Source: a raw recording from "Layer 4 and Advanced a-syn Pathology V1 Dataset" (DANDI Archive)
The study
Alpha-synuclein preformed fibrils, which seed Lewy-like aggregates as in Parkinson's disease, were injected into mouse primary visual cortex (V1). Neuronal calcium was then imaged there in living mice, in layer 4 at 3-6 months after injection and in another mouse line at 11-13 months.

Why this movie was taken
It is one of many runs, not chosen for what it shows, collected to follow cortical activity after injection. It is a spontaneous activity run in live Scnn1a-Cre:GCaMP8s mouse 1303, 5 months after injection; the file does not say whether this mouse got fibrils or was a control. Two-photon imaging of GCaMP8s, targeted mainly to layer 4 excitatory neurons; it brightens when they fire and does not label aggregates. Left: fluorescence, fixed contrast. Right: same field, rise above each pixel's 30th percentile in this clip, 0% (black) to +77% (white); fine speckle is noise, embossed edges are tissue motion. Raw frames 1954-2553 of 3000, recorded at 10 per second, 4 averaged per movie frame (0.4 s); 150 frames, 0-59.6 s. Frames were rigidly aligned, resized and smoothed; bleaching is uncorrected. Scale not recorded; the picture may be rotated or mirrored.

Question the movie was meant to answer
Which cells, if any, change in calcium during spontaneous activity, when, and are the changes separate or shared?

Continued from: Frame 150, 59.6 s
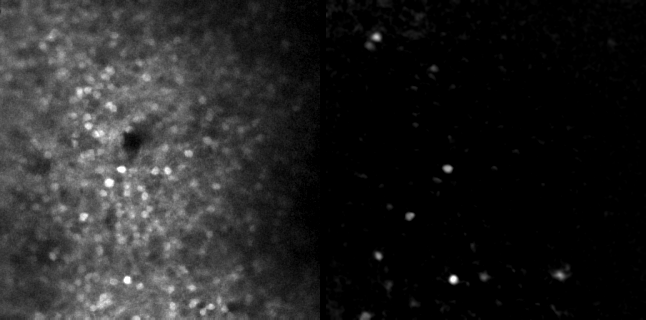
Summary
Layer 4 excitatory neurons receive thalamic and cortical input and excite one another, while inhibition normally keeps firing sparse. When they spike, calcium enters and GCaMP8s brightens, then dims as calcium is cleared; clear single bursts here often halved in about 0.6-1 s. Small, changing sets of neurons fired in individually timed bouts over a fluctuating field-wide signal. Early activity was scattered, with near silence at 3.6, 12.8 and 21.2 s, but four separate neurons fired together at 7.6 s. At 27.2 s several neurons flared; of the two brightest, one was near baseline by 33.2 s, while the other stayed bright to 36.4 s, probably by repeated spiking. Joint recruitment was strongest at 36.4, 38.0 and 48.4 s, when about eight, twelve and nine neurons started within one 0.4 s step. Several cells still stood out in the last frame with almost no haze around them. Haze recurred, notably at 9.6, 17.6, 22.0, 36.4, 39.2 and 51.6 s. Somata clearly lost focus at 36.0-37.2, 38.0 and 54.8 s, but kept their contrast in the haze at 9.6, 17.6, 22.0 and 51.6 s.

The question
The movie shows both. Scattered somata change individually: one neuron bursts at 13.6 s against nearly quiet neuropil, the brightest two of 27.2 s separate by 33.2 s, and isolated cells remain at 10.4, 47.6 and 59.6 s after the haze has gone. Starts are also shared by subsets more often than randomly shifted traces would give. The 48.4 s set is the cleanest, because the plane was steady; those at 36.4 and 38.0 s overlap displacement. How far the field-wide haze is neuronal stays unresolved: the sensor-free vessel brightens in proportion, and the haze often ends faster than single-cell bursts decay, so overall or out-of-focus light contributes. The staged changes around 9.6 s and the ramp at 15.2-17.6 s are better candidates for common input. With treatment unknown, nothing here can be attributed to synuclein.

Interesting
1. Touching neurons beneath the vessel have largely independent timing: one stands out alone at 10.4 and 47.6 s, the other at 59.6 s, yet both are raised at 48.4 and 54.8-56.4 s, and over the clip their signals are uncorrelated. Different inputs with occasional shared drive would explain this; mutual inhibition is not needed. Confidence is moderate for separate activity, low for mechanism. Test with separate, neuropil-corrected traces over the full run and paired stimulation.

2. The lower strong neuron stayed bright for about nine seconds, with dips and recoveries, while its partner faded sooner. Prolonged firing fits better than slow calcium clearance; altered excitability is possible. Confidence in prolonged high calcium is fairly high, in cause low. Test with targeted electrophysiology, then compare fibril and control mice with aggregates labelled.

3. Two of the largest joint starts, at 36.4 and 38.0 s, fall in a movement-linked episode, but the 48.4 s one does not. Arousal might recruit changing subsets, or moving tissue might bring cells into focus. In other mice, V1 excitatory neurons were largely unresponsive to locomotion in darkness but enhanced during visual stimulation (PMC5030095), so lighting matters. Confidence is low. Test with pupil and locomotion recording, a calcium-insensitive reference fluorophore and volumetric imaging.

